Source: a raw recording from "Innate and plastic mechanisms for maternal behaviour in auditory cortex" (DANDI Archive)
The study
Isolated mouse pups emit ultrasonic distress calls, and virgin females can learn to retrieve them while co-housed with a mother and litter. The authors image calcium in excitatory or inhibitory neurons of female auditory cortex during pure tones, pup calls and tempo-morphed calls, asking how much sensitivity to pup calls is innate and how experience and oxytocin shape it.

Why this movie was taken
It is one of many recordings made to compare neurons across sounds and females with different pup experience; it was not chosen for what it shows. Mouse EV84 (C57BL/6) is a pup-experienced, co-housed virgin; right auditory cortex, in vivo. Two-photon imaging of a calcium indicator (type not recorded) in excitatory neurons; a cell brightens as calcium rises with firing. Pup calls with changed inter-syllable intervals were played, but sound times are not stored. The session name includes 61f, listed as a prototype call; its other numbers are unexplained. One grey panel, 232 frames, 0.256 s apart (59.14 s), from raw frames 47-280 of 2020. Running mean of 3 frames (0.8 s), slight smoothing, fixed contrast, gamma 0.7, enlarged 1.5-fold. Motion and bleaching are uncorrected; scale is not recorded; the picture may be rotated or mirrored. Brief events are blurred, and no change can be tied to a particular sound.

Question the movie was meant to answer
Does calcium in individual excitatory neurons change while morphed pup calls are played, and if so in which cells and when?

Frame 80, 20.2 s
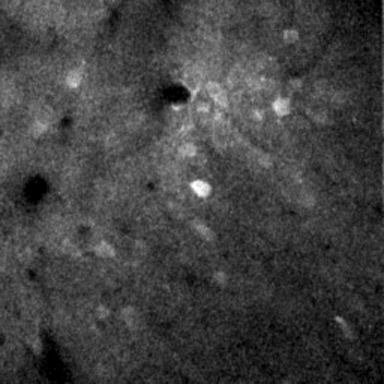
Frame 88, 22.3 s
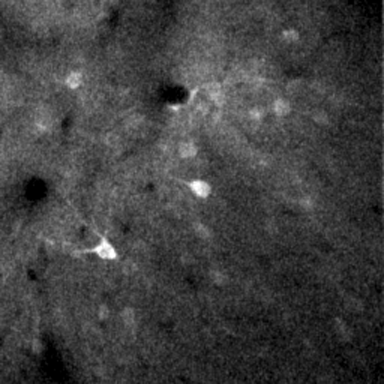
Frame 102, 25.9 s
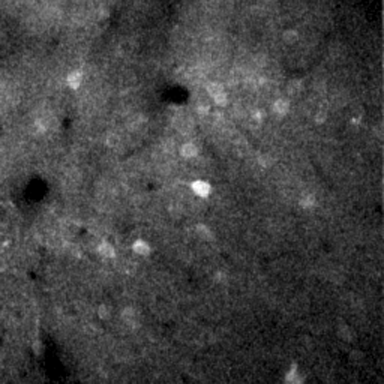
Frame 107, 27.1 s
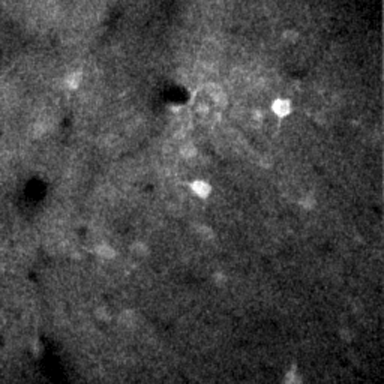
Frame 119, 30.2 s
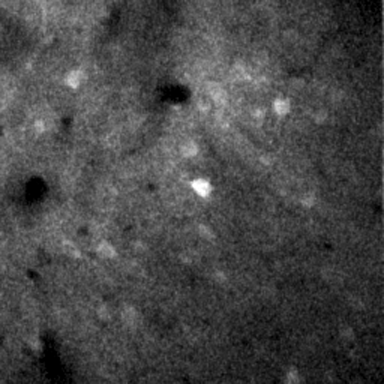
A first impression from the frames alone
A vessel-hugging fork and crescent light three times as a unit, with no active parent soma. Frames: the fork and crescent brighten together near 21, 27 (weaker) and 32-33 s, roughly 6 s apart, then stop. The descending branches are clearest at 21.8 and 32.0 s and fade before the fork, and the crescent lasts longest (still faint at 35.3 s). Surrounding somata change much less, so focus alone is unlikely. Knowledge: astrocyte endfeet wrap vessels and show calcium events lasting seconds. Inference: this could be off-target indicator in an astrocyte endfoot or mural cell, or neuronal branches that happen to abut the vessel. The ordered fading, branches then fork then crescent, could reflect calcium persisting longest at the vessel wall. If vascular or glial, it is an unplanned perivascular signal in an excitatory-neuron recording.

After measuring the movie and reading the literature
Vessel-side flash is more likely neuron than glia
A bright fork and crescent beside a blood vessel in one mouse's auditory cortex flash together three times in a minute; their speed and a long thin branch suit a nerve cell or dendrite lying against the vessel better than a glial cell, but no test here identifies the cell.

What cannot be tested comes first: without a z-stack, cell marker, scale or known indicator, the identity of this structure is inferred, and the case is one structure with three events in one clip.

What is seen is solid. A fork and crescent on the margin of a dark vessel profile brighten together in 3 of 3 events, near 21.0, 27.1 and 32.4 s. They correlate at 0.95, and a neck joins them to descending branches in both large events. One thin process runs several soma widths into tissue; 7 of 7 segments stand out in events 1 and 3, and 4 of 7 in the independent weak event 2.

Processing could not easily have made it. Shifts are at most a pixel and focus measures do not follow the signal. The three-frame mean does lengthen rises and blur timing. Display clipping matters: about half the fork pixels and a third of the crescent pixels are at or beside it. Excluding them, branches still fade before the crescent in two of three events, but branches before fork is unresolved. The reported sequence is thus only partly confirmed. The excerpt covers about 11% of the raw recording, so 'then stop' is local.

A neuron, as soma or dendritic branch point, is my preferred reading at about 78%. Width and decay of the large events fall within those of 17 clear soma events in 12 cells. Thin processes also decay faster than somata here, clearly in 3 of 5 events, as reported for layer 5 neurons (PMC6974354). A whole-cell astrocyte event should be slower, and a brief one should be smaller (PMC5524333).

Several measurements go against that reading. Both large events rise more slowly than 16 of 17 soma events. The weak event is narrower than all 17. The lit area matches a soma, but its widest part is narrower than 7 of 7 somata in event 1 and 6 of 7 in event 3. No resting cell outline is visible. These keep an astrocyte at about 15% and make a dendrite or out-of-plane cell as likely as a soma. Walls away from the signal do not follow it, giving no support to a mural cell.

The first reader listed neuronal branches abutting the vessel as one option; that part is favoured, the glial or vascular emphasis is not. In the same field in another recording the unit is silent while neighbours fire, which a sparse neuron or a quiet glial cell would both show. The source paper could not be read. What remains new is only this one unit's position on a vessel.

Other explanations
1. Astrocyte with endfoot, off-target indicator, about 0.15. For: wall-hugging shape, radial processes, slower rise than neighbours, crescent lasting longest. Against: three whole-unit events in 12 s, each about 1-3 s wide. Global GCaMP6f astrocyte events have normalised area about 6 s and maximum rise about 35% of peak per second (PMC5524333); the large events here cover 10-90% in 0.8-1.0 s, about twice as fast or more. Short (<2 s) astrocyte events are described as under 5 um; the unit spans several soma widths. Indicator and scale are unknown, so not excluded.
2. Mural or endothelial cell, about 0.03. Against: branches enter tissue; walls away from the signal do not track it (left r=0.21, top r=-0.01). Dark area does dip during events, but spilled light confounds it.
3. Focus or motion artefact, about 0.02. Against: sub-pixel shifts, flat focus proxies.
4. Separate structures active together, about 0.02. Against: 3 of 3 joint events and a joining neck.

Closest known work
Nearest opened: PMC6974354 (passages). Layer 5 neurons in mouse V1: calcium highly correlated across trunk, tuft and soma, rise and decay slower in soma than dendrite. Same: connected branches coactive, thin parts faster. Differs: traced cells, other area, no vessel. Left as new: only that one such unit lies on a vessel wall in this field.
PMC5524333 (opened, passages): awake-mouse astrocyte GCaMP; global events multi-second, microdomains <5 um and <2 s. Same: possible glial source. Differs: slower or smaller than this unit.
PMC4632942 (opened, passages): astrocyte hotspots concentrated in somata and endfeet. Same: wall signal. Differs: spot-like domains.
PMC10849963 (not opened; abstract): glutamatergic axons contacting arteriolar muscle. Differs: no contact or junction is shown here.

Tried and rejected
- First control somata were misplaced by about 26 px; replaced in a check.
- Full fading order branches, fork, crescent: narrowed after the clipping test.
- 'Kinetics the same as neighbouring somata': narrowed to width and decay; rise came out slower.
- 'Soma-sized': narrowed; area fits, width does not.
- Constriction: dark area dips but distant walls do not follow.
- 30.5 s bump as a fourth event: field-wide.
- The fibre above the vessel is separate: r=0.15, other times.
- Fine branches beyond the descending one: event 1 and 3 maps agree weakly outside the core (r=0.18, 0.01 far away), so not relied on.
- Branch lead of about 0.3 s in 2 of 3 events (0.05 s in event 2): not read as propagation, since faster decay also produces it.

